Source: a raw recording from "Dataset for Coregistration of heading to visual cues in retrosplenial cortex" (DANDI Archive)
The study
Awake mice are head-fixed under a two-photon microscope in an air-floated circular chamber with visual cues on its wall. A motor turns the chamber and the mouse walks with the floor, so its heading relative to the cues changes while its head stays still. The study asks how retrosplenial cortex aligns the sense of heading with visual landmarks.

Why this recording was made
It is one of many, from a session where the wall cues were swapped between recordings, and was not picked for its content. Female mouse SKKS091 (TITL-GCaMP6s, Slc17a7-Cre) expresses GCaMP6s, which brightens when a neuron fires, in excitatory cell bodies and neuropil. One grey fluorescence panel, 2.18 µm per pixel (about 830 µm wide), 180 frames, 0.3 s apart, 0 to 53.7 s. Chamber still 0 to 3.8 s (heading about 161 degrees), then turning at about 20 degrees/s to the end; full turns completed at 21.7 and 40.0 s. Each frame averages 3 raw frames, with 2x2 binning, slight smoothing and fixed contrast; no motion or bleaching correction. Lighting during the clip is not recorded; the view may be rotated or mirrored.
Question for the movie: does fluorescence in cells or neuropil change over the clip, where and when, and is any change related to chamber movement or heading?

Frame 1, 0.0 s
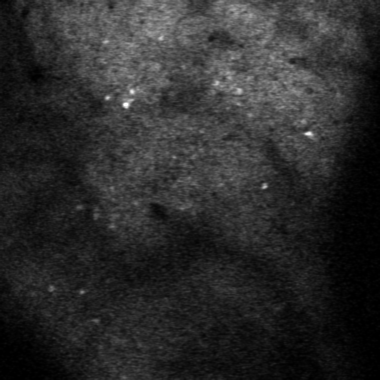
This is most likely retrosplenial cortex, the study's target, where excitatory neurons receive visual input and head-direction signals from the thalamus and other regions. In other work, some of these neurons fire over a limited range of headings, and landmarks help anchor that tuning. When a neuron fires, calcium enters and GCaMP6s brightens within a few hundred milliseconds, then fades over a second or more, so individual spikes blur together. Neuropil, the mesh of dendrites and axons between cell bodies, reports pooled activity. Turning the chamber will test whether either signal follows heading, or instead follows movement and arousal.

For now the chamber is still and the mouse faces about 161 degrees. Neuropil gives a diffuse glow, and only about a dozen compact spots stand out, several of them about 10–15 µm across, as expected for cell bodies. The brightest are a cluster of three and a lone cell on the opposite flank. Most neurons are not resolved above the neuropil, which fits sparse firing, since resting GCaMP6s is dim. Dark patches and bands are probably blood vessels absorbing light, and the uneven glow may reflect depth, expression or optics. One frame cannot separate firing cells from constantly bright ones, so this is only the baseline.

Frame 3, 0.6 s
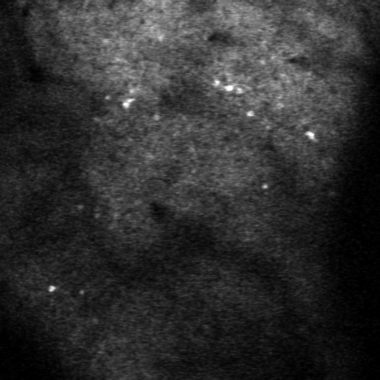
A few excitatory neurons become active while the chamber is still, so neither rotation nor a changing heading triggered them. One cell, barely distinct from the neuropil at first, lights up over both intervals between two dimmer neighbours about 30 µm away. Another, roughly 70 µm from it, brightens in steps, and a third, more than half a millimetre away, is already brighter by 0.3 s. Such rises fit calcium entering during short bursts of spikes, staggered rather than strictly synchronous.

Meanwhile two of the original cluster of three fade, probably as calcium is cleared after earlier firing, while the third stays bright. The vessels hold their places and cells change in opposite directions, which argues against a sideways shift. The neuropil between cells already glows about 8% brighter, a small widespread rise that suggests pooled input is growing too. These neurons may prefer this heading, but ongoing activity, arousal or small movements could equally drive them.

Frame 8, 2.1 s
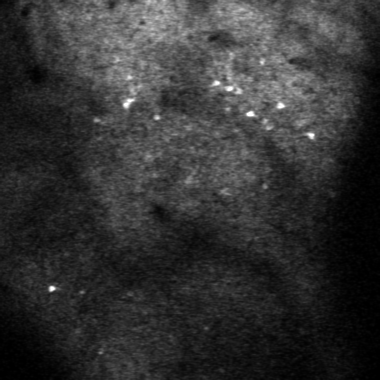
The cortex becomes more active as a whole while the chamber is still: the neuropil, which reports pooled dendrite and axon activity (PMC5519560), glows about 17% brighter than at the start, in every part of the imaged cortex. The pattern of dark, unlabelled profiles is unchanged and the tissue has moved less than 1 µm, so refocusing does not explain it; arousal or movement of the mouse probably does, though nothing here records either.

The few neurons that were already active keep their calcium signal. The central neuron of the trio dims only slightly, and the other two recruited earlier remain bright. Repeated spiking could hold calcium up, but slow GCaMP6s decay could also contribute.

One neuron about 70 µm from the second of these cells brightens most clearly, with a small rise at 1.2 s, a partial decline to 1.8 s, then a strong rise in the last 0.3 s. Several fainter spots share that rhythm, and the neuropil dips and recovers with them, which fits a common drive more than tissue motion. With heading fixed, none of this can be caused by rotation.

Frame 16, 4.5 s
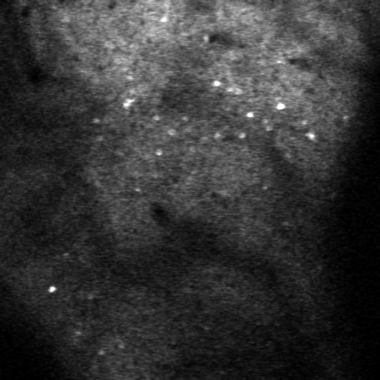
A new group of excitatory neurons lights up just before the chamber turns, as activity across the cortex nears its height. At 3.3 s at least three cell bodies, about 50–130 µm apart in a patch that had been almost free of bright cells, rise above the neuropil and stay bright, so rotation did not start their signal. The neuropil itself is now 20–24% brighter than at the start. The pattern of dark profiles in the tissue stays the same, so these are better explained by real firing on a wave of shared input than by a change of focus.

Rotation then begins at 3.8 s and reaches only about 11 degrees. A neuron far from this group, faint at 3.6 s, is clearly brighter by 4.2 s, and one within it appears at 4.5 s as a ring, as expected when GCaMP6s is excluded from the nucleus. Meanwhile the trio's central neuron dims after 3.6 s, probably clearing calcium, and the neuron that rose at 2.1 s stays bright. Turning adds nothing clear to the neuropil, which was already high. Arousal or movement of the mouse could drive the early wave; heading, being fixed, could not.

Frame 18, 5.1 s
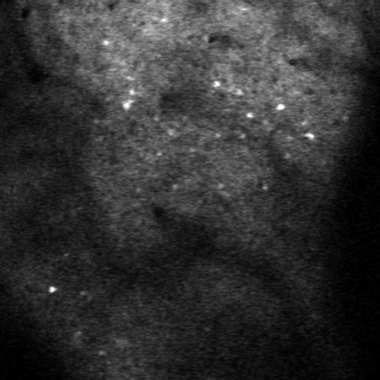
The wave of activity that built up before the turn begins to ebb as the heading change reaches about 24 degrees, while two other excitatory neurons come on. The neuropil falls from about 24% to 16% above its starting level in 0.6 s. One new cell lies about 30 µm from the cluster's persistently bright neuron and is clear by 4.8 s; its position is that of the cluster's upper cell, which had faded almost to nothing by 4.2 s. The other, about 120 µm away, starts to brighten at 4.8 s and is strong by 5.1 s. Staggered, stepwise rises fit calcium building up during bursts of spikes.

The group that appeared before the turn, including the ring-shaped cell, fades over both intervals together with the neuropil. That timing fits shared input being withdrawn and calcium clearing. The tissue is displaced by 1–2 µm, but its pattern of dark profiles is unchanged, so refocusing is at most a small part.

Several of the brightest neurons persist through the heading change, so their signal is not narrowly heading-tuned so far, though slow decay may hide tuning.

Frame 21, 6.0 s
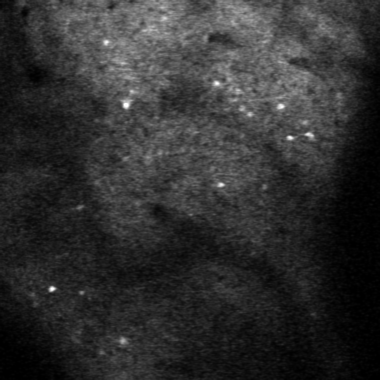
The early wave of cortical activity subsides as the turn goes from about 24 to 42 degrees, while at least three excitatory neurons probably fire on their own schedules. The neuropil drops from about 16% to 9% above its starting level, and a group of faint cells fades with it by 5.7 s. The pattern of dark profiles in the tissue holds steady, so falling shared input and calcium clearance explain this better than tissue moving through focus.

The clearest riser, about 45 µm from a persistently bright neuron, jumps from barely visible at 5.1 s to bright by 5.4 s and stays so, as expected from a spike burst followed by slow GCaMP6s decay. A distant cell builds up at 5.4 and 5.7 s, and another, already faintly visible, brightens mainly in the last 0.3 s. These scattered, staggered onsets run against the falling neuropil, which argues for separate drives, but each cell could be tuned to heading or driven by walking or visual motion. Several persistent neurons stay bright. Only a return to the same headings can test tuning.

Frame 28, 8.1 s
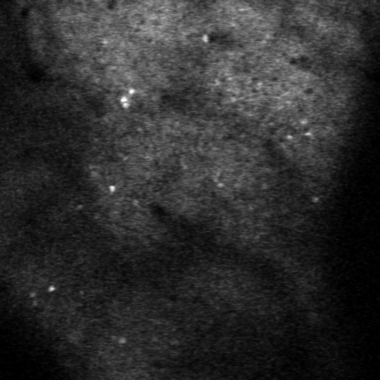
The active set of excitatory neurons turns over as the turn advances from about 42 to 85 degrees. Beside the cluster's persistently bright lower cell, a neighbour about 15 µm away emerges at 6.6 s and stays bright; the upper cell, about 25 µm farther on and visible again since 4.8 s, strengthens by 7.2 s. About 180 µm from them, a neuron barely detectable at 6.6 s is strong by 7.2 s and stays so. These staggered, lasting rises fit bursts of spikes. A cell at a vessel edge brightens too.

Meanwhile, several other neurons fade over different times: one declines from 6.3 s, while another weakens slowly at first and is much dimmer by 7.2 s. They probably fired less and cleared calcium. The handover makes heading-selective firing plausible, but visual motion, walking and ongoing activity remain alternatives. The neuropil settles from about 9% to 4% above its starting level, the tail of the earlier wave, so the new rises are confined to scattered cells.

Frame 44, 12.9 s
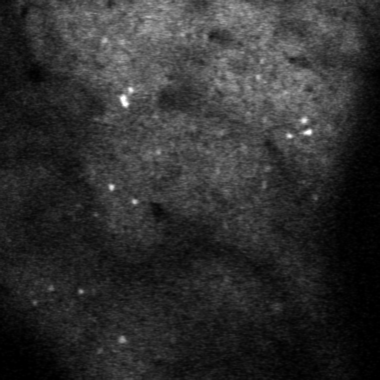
Excitatory neurons fire in a staggered sequence as the turn advances from about 86 to 183 degrees. In one group of three cells 30–45 µm apart, one is strong by 9.0 s and stays so, a second is clearly bright by 9.6 s, peaks around 10.5 s and then weakens, and the third strengthens only by 12.9 s. Two others nearby, about 90 and 145 µm from the second, are clear by 9.6–10.5 s and largely lost by 12.9 s, fitting spike bursts followed by calcium clearance. Their limited span of turn, about 40–50 degrees, is what heading tuning could produce, but one pass cannot show it.

A separate cell about 60 µm from a persistent neuron becomes bright by 12.0 s. Several faint spots emerge together at 12.9 s, when the tissue is displaced by about 2 µm, so movement may contribute to the latest changes. The cluster is bright throughout: its lower cell has persisted, its upper cell had lapsed and returned early in the turn, and its middle cell joined at 6.6 s, so narrow tuning is unlikely at least in the lower one. Neuropil varies by only about 5%.

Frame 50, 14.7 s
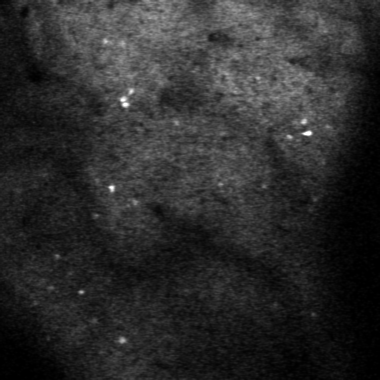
Excitatory neurons continue a staggered handover as the turn advances from about 183 to 219 degrees. The neuron that brightened by 12.0 s, about 60 µm from a persistent cell, weakens over several frames and is faint by 14.7 s, probably as firing drops and calcium clears. Another, about 125 µm from the tight bright cluster of three, emerges at 13.2 s, stays visible through 14.1 s, then fades. Such limited activity is compatible with heading tuning, but GCaMP6s decay shifts and widens the apparent range, and visual motion or walking could also drive it.

Some faint spots noted at 12.9 s fade again, while a few others emerge by 14.7 s; tissue moving through focus could explain part of this. Two touching cells in the cluster also become easier to separate, which suggests a small shift in position or depth. Most of the brightest cells persist past half a turn, and neuropil shows no surge, so activity still changes mainly in scattered neurons.

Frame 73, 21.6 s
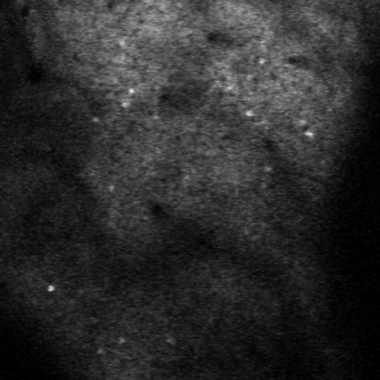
Several long-active excitatory neurons lose calcium as the turn goes from about 220 to 359 degrees, and a few others take over. The middle cell of the tight cluster weakens from about 17 s and is essentially gone by 20.4 s. Its lower neighbour dims, recovers near 18 s and dims again, while the upper one persists. A bright cell about 195 µm from the cluster declines from 17.1 s and is faint by about 20 s. These gradual falls fit reduced firing, so earlier persistence did not rule out broad heading tuning.

Meanwhile a neuron brightens by about 15.9 s, and two others, about 115 µm apart, are clear by 19.2 s; one of these strengthens by 21.6 s. The tissue also jerks by about 3–4 µm and springs back at 15.6, 17.7, 19.5 and 20.7 s, probably as the mouse steps or adjusts posture; such brief jerks can make cells flicker but not fade over seconds.

The mouse now nearly faces its starting direction. The cluster is weak, but the strengthening neuron sits where one was bright at this heading before the turn, a hint of recurrence, although it rose about 50 degrees early. Neuropil shows no surge.

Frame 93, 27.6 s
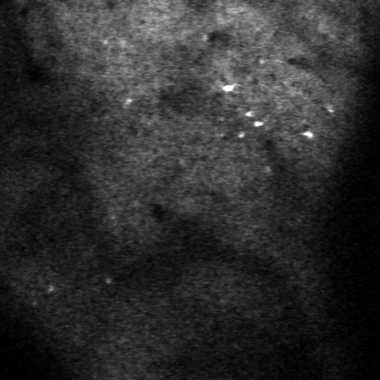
Neighbouring excitatory neurons become strongly active in sequence as the mouse starts its second turn, now about 120 degrees in. One, barely above the neuropil at 21.6 s, is distinct by 22.5 s and brightens until it is among the strongest cells. About 100 µm away, a second emerges beside an already bright neuron, is clear by 23.7 s and stays strong. A third, about 45 µm from that one, appears only at about 27.3–27.6 s. Seconds-long growth fits repeated spiking that adds calcium faster than it is cleared.

By position, the first cell and the already bright neuron are two that lit up at 0.6 s, at the heading the mouse has just revisited. That hints at heading-linked firing, but both now stay active far past the range over which they faded in turn one. The late cell was silent when these headings first passed at 9–10 s.

On the opposite flank, the upper cell of a pair drops out at 24.0 s, returns at 24.6 s, then fades; its lower partner falls to about half from 24 s and recovers by 27.3 s. The tissue jerks by 4–5 µm at 24.0–24.3 s, so movement contributes to the first dips. The distant lone neuron weakens. Neuropil shows no sustained surge.

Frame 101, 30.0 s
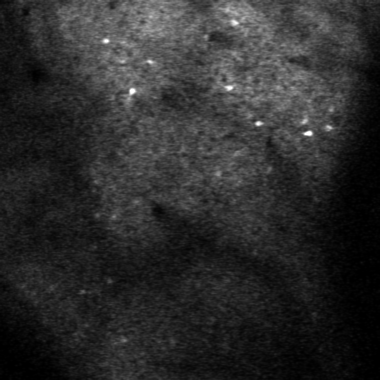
Excitatory activity passes to other neurons as the second turn advances from about 120 to 169 degrees. The late neuron that appeared by 27.6 s is nearly gone by 28.8 s, its bright neighbour is lost more gradually by 30.0 s, and the strongest cell dims slightly, all fitting less firing and calcium clearance.

On the opposite side, the lone cell beyond the original cluster, dim at 27.6 s, strengthens by 28.5 s and stays bright. About 125 µm away, the original cluster's upper cell, dark since about 27 s, lights up again between 29.1 and 29.7 s, probably after a spike burst. Its faint tail points to where the cluster's lower cell lies, so it is probably that cell, still dim, rather than a dendrite. A distant neuron emerges at 29.1 s and strengthens by 29.7 s.

The cluster's upper cell was also active at these headings in turn one, but it has been active at many others, so this says little about tuning. A few more spots appear together at 30.0 s, so movement may contribute. Two bright neurons persist, and neuropil shows no surge.

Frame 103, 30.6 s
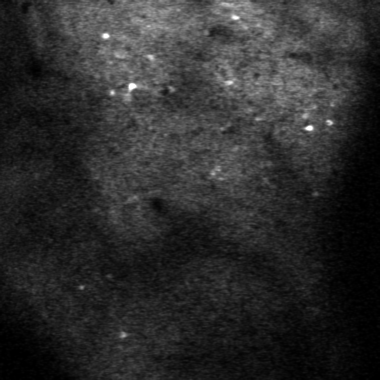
The cortex itself moves under the microscope as the turn passes about 170 degrees, so most changes here probably reflect mechanics rather than firing. Cells and vessels all shift the same way by about 11 µm, with cell bodies smeared along that direction at 30.3 s and compact again, still displaced, at 30.6 s. A step, groom or postural push against the head fixation could do this; the chamber has been turning for many seconds without such a jolt, so rotation alone is a poor explanation.

Depth changes too, because the pattern of dark profiles no longer matches that seen before. One bright neuron drops to a faint trace and another dims within 0.3 s, faster than GCaMP6s clears calcium, while a small dark vessel profile and a few faint cells come into view. A cell about 45 µm from the cluster's upper cell emerges by 30.3 s; firing or refocusing could explain it.

The brightest neurons persist through the shift. Neuropil is up by about 4%, too little to interpret during the jolt. Cell changes across this moment are weak evidence for heading tuning.

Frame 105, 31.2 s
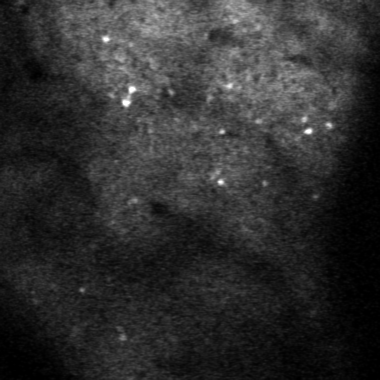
The cortex shifts back by about 6 µm over two intervals, settling after the jolt, while the turn is still near 180 degrees. Depth recovers too: the cell that emerged by 30.3 s about 45 µm from the cluster's upper cell fades, and the small dark vessel profile beside it becomes less distinct. Refocusing therefore explains that cell's brief appearance better than firing.

At the end of the tail, a dim patch about 30 µm from the upper cell becomes a bright, compact body by 30.9 s and stays bright at 31.2 s. Its position is that of the cluster's lower cell, which had faded by 29 s, so the tail marked a separate neuron coming back. Two other neurons, about 110 µm apart, jump from faint to bright by 30.9 s and stay so; refocusing could account for part of this, since their timing matches the tissue's return.

At the same time the neuropil climbs to about 7% above its level before the jolt, in tissue whose pattern of dark profiles is nearly restored. A wave of shared activity, perhaps linked to the movement or arousal behind the jolt, probably begins here. Tuning remains untested.

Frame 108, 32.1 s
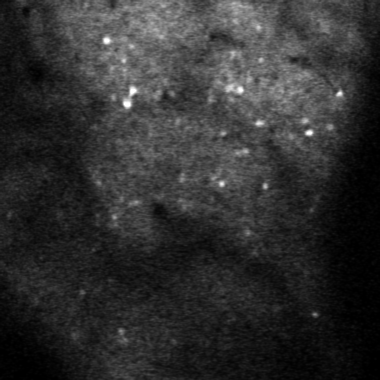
A wave of activity follows the jolt: the neuropil peaks about 11% above its earlier level at 31.5–31.8 s, and about twice as many cells stand out as just before the jolt. One, about 25 µm from an already visible cell, emerges by 31.5 s and is strong by 31.8 s; it was one of those lit at the start of the recording. A third, at the far flank, goes from dark to bright by 31.8 s. Both persist, as expected when bursts load calcium that GCaMP6s reports for a second or more. Another, about 80 µm from the first, is partly restored after being cut off by the jolt, so refocusing explains it better. The cluster's lower cell stays bright.

The mouse probably moved or became aroused, since the chamber's recorded heading gains only about 27 degrees from 30 to 32 s instead of 41, reaching about 198. What slowed it is not recorded. By 32.1 s the tissue shifts again by about 4 µm and many faint spots appear while others dim, so these late changes partly reflect motion. The first turn passed these headings at about 13–14 s without such a wave, which argues against heading as its cause.

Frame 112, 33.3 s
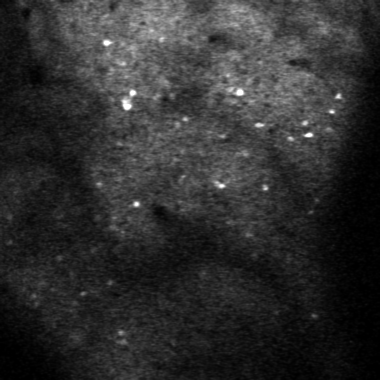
Activity recruited after the jolt is still high as the second turn advances from about 198 to 224 degrees, with the neuropil 5–8% above its earlier level. The clearest new firing, about 50 µm from a dark vessel profile, builds from 32.4 s to bright by 33.0 s and stays so, as expected when repeated spikes load calcium. By position it is the neuron that was bright in turn one at about 12 s, roughly 50 degrees earlier in the turn, so its firing does not return at the same heading. A pair about 20 µm apart appears by 33.0 s, first one cell and then the other, which a single movement pulse would not readily produce.

The tissue also shifts by about 4 µm, so some cells emerging or sharpening at 32.4 s, and some of the faint spots from 32.1 s that disappear, may reflect movement.

At 33.3 s a cell separates beside the lower neuron of the original cluster. It lies at the middle cell's position, and the middle cell was active at these headings in turn one (about 14–15 s). It had been active over most of that turn, so the overlap is only a hint of tuning.

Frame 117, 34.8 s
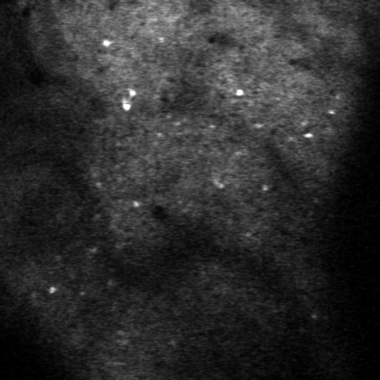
The wave that followed the jolt dies away: the neuropil is back at its earlier level by 34.8 s, and most of the excitatory neurons that change lose calcium as the second turn advances from about 224 to 255 degrees. The neuron near the dark vessel profile weakens, and one cell of a touching pair in mid-field declines over several frames, fitting reduced firing and GCaMP6s decay. Several neurons on the far flank also dim, and the newer 20 µm pair fades too. The tissue stays displaced by about 3 µm but steady, so these losses are better explained by less firing than by movement.

One neuron instead fires strongly. In a sparse area far from the original cluster, it emerges by 34.5 s and is bright by 34.8 s, as expected from a spike burst loading calcium. By position it is the distant lone neuron that was bright at the start of the recording and had faded by about 30 s.

The cluster's middle cell stays visible, dimmer than its lower neighbour, so its activity again overlaps the first turn's range (about 15–17 s), still only a hint of tuning. A faint, partly ring-shaped body, probably another neuron, appears beside the upper cell.

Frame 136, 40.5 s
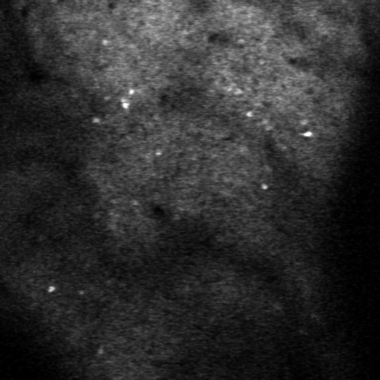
Long-active excitatory neurons lose calcium as the second turn closes (from about 255 to 360 degrees, then 11 into the third), while a few others fire. A bright mid-flank cell holds until about 37.5 s but is nearly lost by 38.7 s; the lone cell beyond the original cluster, and the one near the dark vessel profile, decline more gradually. All fit reduced firing and GCaMP6s clearance.

Two cells, about 70 and 125 µm from the cluster's lower neuron, are clear by 39.6 s and persist, as spiking would produce. Another, about 50 µm from the lost mid-flank cell, comes on at 39.9 s and is bright by 40.5 s. By position it is a neuron that was also active around this heading at the start of the recording and when turn one closed. This is the best hint yet of heading-linked firing, although it has been active over wide ranges of other headings too. Some cells dip at 37.8 s, just as the tissue steps back by about 2 µm, so movement contributes.

The cluster's lower neuron stays bright and its middle cell visible, whereas in turn one the lower had weakened and the middle had vanished at this point, which weakens the heading hint for the cluster. Neuropil shows no surge.

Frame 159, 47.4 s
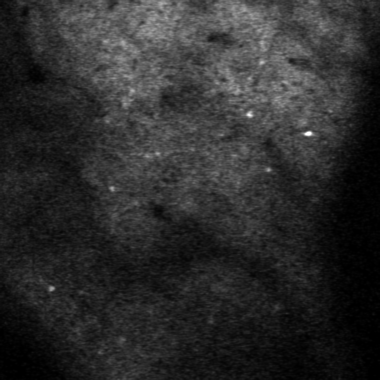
The excitatory neurons hand over activity again as the third turn advances from about 11 to 153 degrees. About 110 µm from the original cluster, one cell fires briefly, clear at 41.7–42.9 s and lost by 43.8 s. Two others, about 60 µm apart, then become active, one by 42.9 s and a stronger one by 43.8 s, before both weaken, as GCaMP6s clearance would produce. By position the first of these two peaked in turn one near 170 degrees and in turn two near 225, but now between 50 and 125, so its firing does not follow heading.

The upper cell of the opposite-flank pair is bright from 42.9 to 45.0 s and fades by 47.4 s, while its partner persists. The neuron that came on as the turn closed nearly vanishes by 45.0 s, then recovers by 46.2 s, probably firing again at a quite different heading.

The original cluster's upper cell peaks at 42.9 s, and the whole cluster is almost gone by 47.4 s. It was bright at these headings in turn one, which argues against stable heading tuning there; the tissue's pattern of dark profiles is little changed, so focus is an unlikely cause. Neuropil shows no surge.

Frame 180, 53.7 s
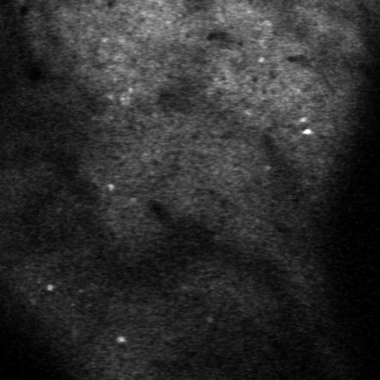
Excitatory neurons keep handing over activity as the third turn advances from about 153 to 280 degrees. The original cluster, almost gone at 47.4 s, recovers by 48.6 s. Its middle cell is strongest from 48.9 to 51 s, then dims by 52.8 s, as a spike burst followed by calcium clearance would produce. A neuron in the sparse area far from the cluster is clear by 50.4 s and stays visible; it was also active in this range of headings in turn one, but not in turn two, so the repeat is weak.

By 52.8 s a bright opposite-flank neuron is nearly lost, while the pair's upper cell returns and one beyond the cluster strengthens. The tissue jerks by about 3–4 µm and springs back at 48.3, 50.1 and 51.6 s and ends displaced again, a rhythm that steps or posture could produce; such pulses may make cells flicker but not change over seconds.

Neuropil shows no surge in this stretch. Over nearly three turns no cell recurs reliably enough at one heading to establish tuning, and the cortex-wide rises came before the turn and after a tissue jolt, not at a fixed heading. Arousal, movement and visual motion remain possible drivers.

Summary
Excitatory neurons in retrosplenial cortex fire in small, changing groups, on top of two cortex-wide waves of activity. Calcium entering during spikes brightens GCaMP6s in seconds-long transients. While the chamber was still, neuropil brightened by 20–24% by 3.3 s and more cells lit up; both subsided from about 5 to 8 s, after rotation had begun at 3.8 s. During turn one, scattered neurons then rose and faded in staggered fashion, with several brief spans at 9–13 s. The cluster's lower cell persisted, its middle cell joined at 6.6 s, and the cluster weakened by 20.4 s. In turn two, neighbouring neurons strengthened by 27.6 s, then several dimmed by 30.0 s. At 30.3–30.6 s the cortex jolted by about 11 µm. As it settled, neuropil rose by about 11% and roughly twice as many cells stood out at 31.5–33 s; this faded by 34.8 s. In turn three the cluster almost vanished at 47.4 s, returned by 48.6 s and later dimmed. Behaviour was not recorded, so what selected the active cells is unresolved.

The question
Yes, fluorescence changes in both cells and neuropil; the movie only partly answers what it relates to. Cells change throughout, both while still and turning. Neuropil rises across the whole imaged cortex at about 0.6–5 s and again at 31–33 s. Focus does not explain the first rise, since the tissue's pattern of dark profiles held steady. Blood-flow effects are an unlikely full explanation: they changed an inert protein's signal by about 1% at running onset in mouse visual cortex (PMC12119086). Rotation is not required, and its onset adds no neuropil rise. Neither wave recurs at its heading on other turns. Heading tuning is not established: across 75 cells, followed after correcting for shifts, activity by heading agreed poorly between turns one and two or two and three, and only weakly between one and three. One neuron came on near the starting heading on all three visits, but was active over wide ranges elsewhere. Fewer than three turns, slow GCaMP6s decay and display clipping of the brightest cells leave tuning untested rather than excluded.

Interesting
1. Neuropil also rose by roughly 20% during the still period in three other recordings checked, two from this mouse and one from another. Arousal, movement, or the end of an earlier rotation could cause this. The rise is certain here, its cause unknown. Pupil and body video, with longer still periods, would separate these.

2. The jolt at 30.3 s is followed by a neuropil rise and many lasting cell rises, and the recorded heading advanced only about 27 degrees from 30 to 32 s instead of 41. A bout of movement or arousal probably recruited neurons; in this mouse's other recordings some jolts, though not all, precede similar rises. Confidence in the jolt is high, in recruitment moderate. Body video and an activity-independent red marker for depth correction would test this.

3. One opposite-flank neuron stays bright through nearly all headings, falling to about half its level at 6–8 s and 24–27 s. It could fire persistently without narrow tuning, or have high baseline calcium or indicator load. Persistence is clear, but its peaks are clipped by the fixed contrast, so modulation there is hidden. Unclipped, higher-resolution imaging for nuclear filling and targeted recording of spikes would separate these.

